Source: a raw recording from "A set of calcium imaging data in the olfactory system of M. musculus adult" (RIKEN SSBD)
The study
The authors use in vivo two-photon GCaMP imaging at several levels of the adult mouse olfactory system and compare activity during nasal airflow and during odors at several dilutions.

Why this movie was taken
It is one trial of a concentration series that also holds guaiacol and acetophenone at other dilutions and blank trials. The mouse is living and tracheotomized, with artificial sniffing, one cycle per 0.6 s (inferred). GCaMP3 (brighter when calcium rises) reports mitral/tufted cells, inferred to be dendrites in glomeruli; no structure is labelled. Odor: guaiacol 1:100, read from the file label. Stimulus times are not recorded; onset at about 55 s is inferred from other trials of the series, and the end is unknown. Both panels show the same 505 x 24 µm strip, 0.66 µm per pixel, enlarged 3x. Top: fluorescence, lightly smoothed. Bottom: dF/F against the mean of 48-53 s, 4 µm blur; black no change, red +30%, yellow +80%, white +150% or more, blue -25%, cyan -50%. Detector offset is not subtracted. 198 frames, 0.111 s apart, each the mean of 3 scans, cover 48.0-69.8 s of a 73 s recording. There is no motion or bleaching correction, so drift can mimic change.

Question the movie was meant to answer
Does the calcium signal change around the inferred odor time, and if so where, when and in which direction?

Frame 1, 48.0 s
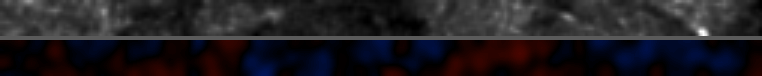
Mitral and tufted cells, the output neurons of the olfactory bulb, are at rest before the odor, with at most weak, patchy calcium fluctuations. Each normally sends an apical dendrite into one glomerulus, where its tuft receives glutamate from sensory axons that all express the same odorant receptor. Excitation opens calcium channels and NMDA receptors, and GCaMP3 brightens; periglomerular and granule cell interneurons restrain the output and can silence cells whose own glomerulus is weakly driven. The brighter, finely textured patches in this strip are probably dendritic neuropil of several glomeruli, and the darker gaps probably interglomerular tissue or vessels. The one small intense spot could be a bright process or cell body.

Because the mouse is tracheotomized, artificial sniffing sets nasal airflow independently of breathing. Airflow alone can drive sensory neurons, some of which are mechanosensitive in other studies, so this baseline is not necessarily silent. Guaiacol at 1:100, expected near 55 s, tests which glomeruli are excited or suppressed beyond that.

Now one broad bright patch lies slightly above its 48-53 s mean while neighbouring areas lie slightly below. Sniff-coupled activity could produce this, but so could noise or small tissue shifts, especially in dim areas, and one frame cannot separate them.

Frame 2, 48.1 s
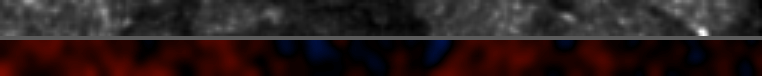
The mitral and tufted cell neuropil is still in its pre-odor state, but its signal has risen slightly and almost together across the strip, well before guaiacol is expected. Patches that were near or just below their mean 0.11 s ago are now weakly above it, well under +30%, while the dim central region stays mixed, with small spots still below.

A rise shared by several probable glomeruli suggests a common drive rather than one receptor's input. An artificial sniff could provide it: airflow would excite many sensory axons at once, and their glutamate would let a little calcium into many tufts. GCaMP3 can begin to brighten within about 100 ms, so the speed is plausible. A small focus shift from heartbeat or breathing could lift the bright neuropil in the same way, and the unchanged texture does not exclude this. If sniffing is the cause, the rise should recur every five to six frames.

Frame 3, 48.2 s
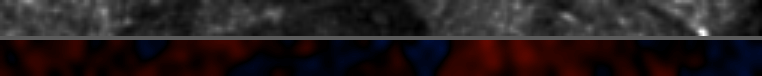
The mitral and tufted cells are still at their pre-odor baseline, and the small shared rise of 0.11 s ago is already waning. The neuropil at the end away from the bright spot has dropped from about +7% to +3% on average, the next bright neuropil before the dim central region from +6% to +3%, and the tissue around the spot from +2% to its mean. The broad bright patch on the other side of the dim region stays raised, at about +7%.

This loss is not too quick for calcium. GCaMP3 fluorescence fell in about 220 ms in beating heart cells, and its off-rate is near 5 per second at 37 °C (PMC4630588), so a brief pulse can lose close to half its signal in one frame. Photon noise is only about 1-2% once averaged over a whole patch, so it explains a shared fall poorly. Airflow-driven input that is ending fits, though a slight focus shift would also lower several areas together. The persistent patch could be a glomerulus with slightly higher ongoing input, but two frames of weak elevation do not establish that.

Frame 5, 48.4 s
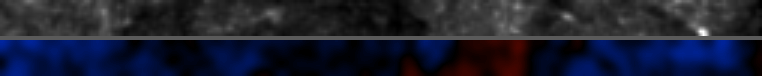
The mitral and tufted cells, still without odor, have moved from a weakly raised state to one weakly below their mean in most of the strip. The neuropil at the end away from the bright spot fell from about +3% to -5% within 0.11 s and then to -8%, while the tissue around the spot went from its mean to -6% and then -10%. The dim central tissue, which should hold fewer labelled dendrites, barely changed. Regions hundreds of micrometres apart fell together, by several times the noise of their averages.

The likely explanation is the waning phase of a sniff-driven cycle: as airflow input pauses, dendrites clear calcium and GCaMP3 dims below an average that includes the peaks. The tissue does not slip sideways measurably, but a focus shift is not excluded yet. A 0.6 s sniff rhythm predicts a new rise peaking near 48.7 s.

The raised patch beside the dim region persists at about +4% but has narrowed. It could be a glomerulus with different sniff timing or longer-lasting input, though uneven tissue movement could also spare it.

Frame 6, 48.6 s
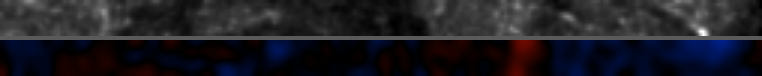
The mitral and tufted cells are still at pre-odor baseline, and the dip shared at 48.4 s is reversing. In the end neuropil the signal has climbed about 8 points within 0.11 s, from -8% to its mean, and the next bright neuropil has nearly followed. The tissue around the bright spot has also turned upward, from about -10% to -6%, but is still low, so recovery is shared but uneven in size.

This is about when the 0.6 s rhythm predicts a new sniff, and a rise this large across some 75 µm is well beyond noise. Airflow-evoked glutamate probably is starting to depolarize many tufts again, though a returning focus shift could still do the same.

The raised patch beside the dim region has weakened over most of its width, leaving a slightly stronger band about 20 µm wide, near +8 to +9%, at its far edge. That is narrower than a typical mouse glomerulus (median effective diameter near 78 µm, PMC12686850). It could be a few active dendrites, but a small shift of bright texture could produce it too, which makes my earlier idea of one glomerulus with longer-lasting input less secure.

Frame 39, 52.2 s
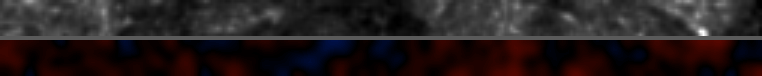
The mitral and tufted cells remain in their pre-odor state, and their calcium is being driven rhythmically, most probably by the artificial sniffs. The end neuropil peaks every 0.60 s, near 48.7, 49.3, 49.9, 50.5, 51.1 and 51.7 s, and swings by about 16 points from trough to peak. The next bright neuropil and the tissue toward and around the bright spot swing nearly in step with it, by about 7-11 points, while the dim central tissue stays almost flat. There is no lasting rise or fall, though a mean near zero is partly built in because this period supplies most of the reference.

Airflow-evoked glutamate release that loads many tufts with calcium, followed by clearance, fits this. Sensory neurons are known to respond to airflow pressure (PMC8007577). Movement fits less well: sideways slip is below about 0.1 µm, and in acetophenone trials of this same field the end neuropil dims and almost loses its rhythm while the odor lasts, although the tissue still receives sniffs. A small breathing-linked focus shift could still add to the swings.

The narrow raised band of 48.6 s did not last as a distinct feature, so I drop my idea of a glomerulus with longer-lasting input.

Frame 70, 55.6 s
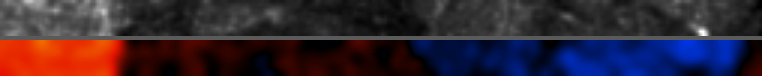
Guaiacol has probably reached the nose, and mitral/tufted dendrites in one glomerulus are now loading with calcium. The neuropil at the end away from the bright spot was about -10% at 55.1 s, passed its mean by 55.2 s, reached about +26% at 55.3 s, sagged to +17%, and now stands near +37%. Its texture is unchanged and its edge is sharp, with about 80 µm in view. That fits one glomerulus whose sensory axons carry a guaiacol-sensitive receptor, and local excitation explains it better than tissue movement. A blank trial of the same field shows no such rise. The step back up may be a second sniff adding input.

Neuropil beyond the dim region, toward the bright spot, stays below its mean, averaging about -12%, and about -14% with patches near -20% around the spot, without the rebound seen at baseline. The tissue around the spot was already sagging from about 54 s. It also dims by about 14% in the blank trial, so this low signal need not be inhibition recruited by guaiacol; a change in the air stream, trace odor in the line or slow drift could be enough. The tissue next to the responding glomerulus rose only weakly, to about +11%, and has already slipped back to about +4%.

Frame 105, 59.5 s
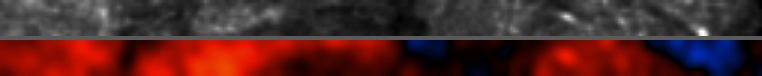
Odor-period activity has spread beyond the first responder, so mitral/tufted dendrites in several probable glomeruli now hold raised calcium. The first glomerulus peaked near +66% at 56.4 s and has since faded to swings between about +12 and +33%. At high odor concentrations, sensory glutamate input often adapts over sniffs in other work (PMC8059884), which is a likely cause. The neuropil next to it stepped up between about 55.8 and 56.1 s, one sniff after the first response began, reached +44%, and now swings between about +24 and +40%. So abrupt a step does not look like slow build-up. It is not purely guaiacol-driven either: in a blank trial this neighbor also rises by about 20%, perhaps from trace odor or the switched air. Neuropil toward the bright spot recovered from its dip at about 56.5 s and has climbed gradually to about +17%, which the blank does not show.

The first two glomeruli swing nearly in opposition in cycle after cycle, the first peaking about 0.2 s before its neighbor. Before the odor they peaked together. The odor has advanced the first by about 0.14 s and delayed the neighbor slightly, as receptor-specific input timing could do; one shared movement could not.

Tissue around the spot remains low, at about -8 to -15%, as it also does in the blank. Brighter, sharper processes and an oblique border there leave some focus shift possible.

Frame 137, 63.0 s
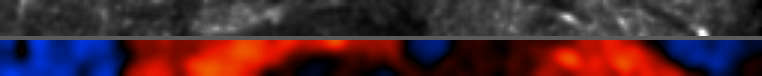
Mitral/tufted dendrites in the first responding glomerulus have switched from excitation to probable suppression, while their neighbours stay excited. Its sniff troughs had already sunk to baseline at 60.8-60.9 s. Between 61.2 and 61.9 s it then fell from about +9% to -18%, and it has since stayed between about -14 and -19%, with a sharp border and a sniff rhythm under half its baseline size. Responses to acetophenone in other trials of this field collapse from about 61.1-61.5 s, so guaiacol has probably just been switched off.

Losing an adapted odor drive explains the fall, but not why it goes below baseline. Acetophenone pushes this same glomerulus to about -24% and nearly erases its rhythm, so -18% may mean that much of its airflow-driven calcium is gone. Interneuron inhibition could do this, but exhausted axonal input is at least as likely: elsewhere, suppressed mitral/tufted calcium nearly always came with reduced glutamate (PMC8059884). Mouse glomeruli are known to invert their activity after an odor ends (PMC13066794).

At about 61.8-61.9 s the adjacent neuropil and the neuropil toward the spot stepped up by roughly 10-15 points, to about +40% and +34%. This could be release from odor-evoked inhibition or one added sniff response. A thin process inside the suppressed glomerulus stays near its mean, perhaps a cell that escapes, though a focus change could expose it. Tissue around the spot is now about -10%.

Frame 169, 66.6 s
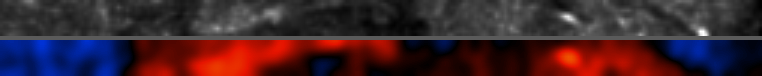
Mitral/tufted dendrites keep the opposed pattern of 63.0 s, several seconds after the odor probably ended. The first responding glomerulus is still suppressed, at about -13 to -23% in the latest cycles, and the adjacent neuropil still holds roughly +22 to +39%, somewhat weaker than before. With their border fixed, continuing inhibition or reduced sensory input fits better than sideways drift. By this time the same adjacent neuropil has returned to within a few percent of its mean in the blank trial and in a trial with guaiacol 27 times more dilute. Its persistence here therefore probably reflects slow clearance of strong guaiacol from the nose, or a long after-response.

The thin process in the suppressed glomerulus has vanished, so I withdraw my idea of a cell steadily escaping inhibition; it was a brief calcium event or a focus change.

Toward the bright spot, one bright process keeps about +45% at its center while the surrounding neuropil has eased from about +28% to +21% averaged over sniffs, perhaps because input there is waning. Tissue around the spot has largely recovered, to about -2 to -9%.

The sniff rhythm continues in all of these regions. The first glomerulus still peaks and dips about 0.1 s before the others, a smaller lead than during the odor.

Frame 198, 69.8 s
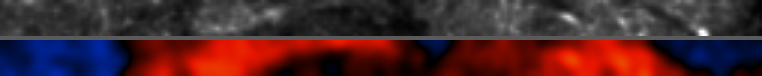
Mitral/tufted dendrites end the movie in the same opposed state, with excited and lowered neuropil side by side, about 8 s after the odor probably ended. The first responding glomerulus is recovering slowly: it averages about -13% in the last cycles, against -19% at 65-66 s. It is still driven rhythmically, dipping to about -18% at 69.4 s and climbing to -7% by 69.7 s, and its swing has regrown to roughly two thirds of its baseline size. Inhibition or weakened input has therefore lowered its average calcium without abolishing sniff-driven excitation. In the blank trial this glomerulus also sinks to about -7% by now, so part of the remaining deficit may be bleaching or drift.

The adjacent neuropil falls to about +19% near 69.5 s and returns to about +30%. Neuropil toward the spot climbs from about +15 to +28% in the same cycle, so much of the unevenness seen there is sniff phase, on top of a slow decline. The tissue around the spot swings between about -10 and -2%, close to its mean.

Regions of both signs now swing nearly together, the first glomerulus leading by only about 0.1 s, so the odor-time separation of sniff phases has mostly closed. A shared airflow drive fits. The lasting excitation is absent from the blank trial at this time, which ties it to guaiacol better than to focus drift.

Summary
Sensory axons carrying one odorant receptor converge on a glomerulus and excite mitral/tufted dendrites, while interneurons limit their output. Before the odor (48.0-55.1 s), dendritic calcium followed a steady 0.60 s rhythm, nearly in step across all bright neuropil, largest (about 16 points) in the end glomerulus and almost absent from the dim central tissue. This fits airflow drive.

At about 55.2-55.3 s, probably on guaiacol's arrival, the end glomerulus brightened, peaking near +66% at 56.4 s and then fading over about ten sniffs. Its neighbor stepped up at 55.8-56.1 s, one sniff later, and then stayed mostly between +20 and +45%. Neuropil toward the bright spot rose gradually from about 56.5 s to +15-20% by 60 s. During the odor the first glomerulus peaked about 0.2 s before its neighbor in every sniff, although they had peaked together before.

Between 61.2 and 61.9 s, when acetophenone responses in other trials of this field also end, the first responder fell below baseline to about -18%, while the neuropil next to it and toward the spot stepped up. The opposed pattern weakened slowly and lasted to 69.8 s.

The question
Yes: the signal changes near the inferred odor time, in both directions. The first glomerulus rises at 55.2-55.6 s, the neighbor at about 55.9 s and the neuropil toward the spot over the next seconds. The first glomerulus reverses at about 61.5 s, probably odor offset.

Not all of this is specific to guaiacol. In a blank trial of the same field, the neighbor still rises by about 20%, about 1 s later than here, and returns after 6 s, and the tissue around the spot dims by about 14%. Trace odor in the line or the switched air could cause these. The first glomerulus's rise and later fall, the spot-side neuropil's rise, and the neighbor's larger and longer rise exceed the blank, so guaiacol is their probable cause. Sideways movement is negligible. Slow drift could contribute a little: the first glomerulus sinks to about -7% late in the blank. Valve times are not recorded, and one blank is a small control.

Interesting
1. One glomerulus switches from excitation to a signal below baseline around odor offset. Mouse glomeruli often invert their activity after an odor ends (PMC13066794), and suppression there may reflect reduced glutamate input rather than lateral inhibition (PMC8059884). I am confident of the reversal and unsure of the mechanism. Glutamate imaging in the same dendrites, then local GABA receptor block, would separate these.

2. The odor pulls apart sniff timing that was shared at baseline: the first responder peaks about 0.14 s earlier and its neighbor slightly later, and most of this closes afterwards. Receptor-specific input timing could cause it. I am fairly confident, because the blank keeps a fixed phase. Varying concentration and recording airflow would test it.

3. The neighbor responds in the blank, to guaiacol at 1:2700 and at 1:100 (about +20, +25 and +35%), but hardly to acetophenone. It may be very sensitive to trace guaiacol. Repeated blanks through clean tubing would distinguish this from a response to the air switch.

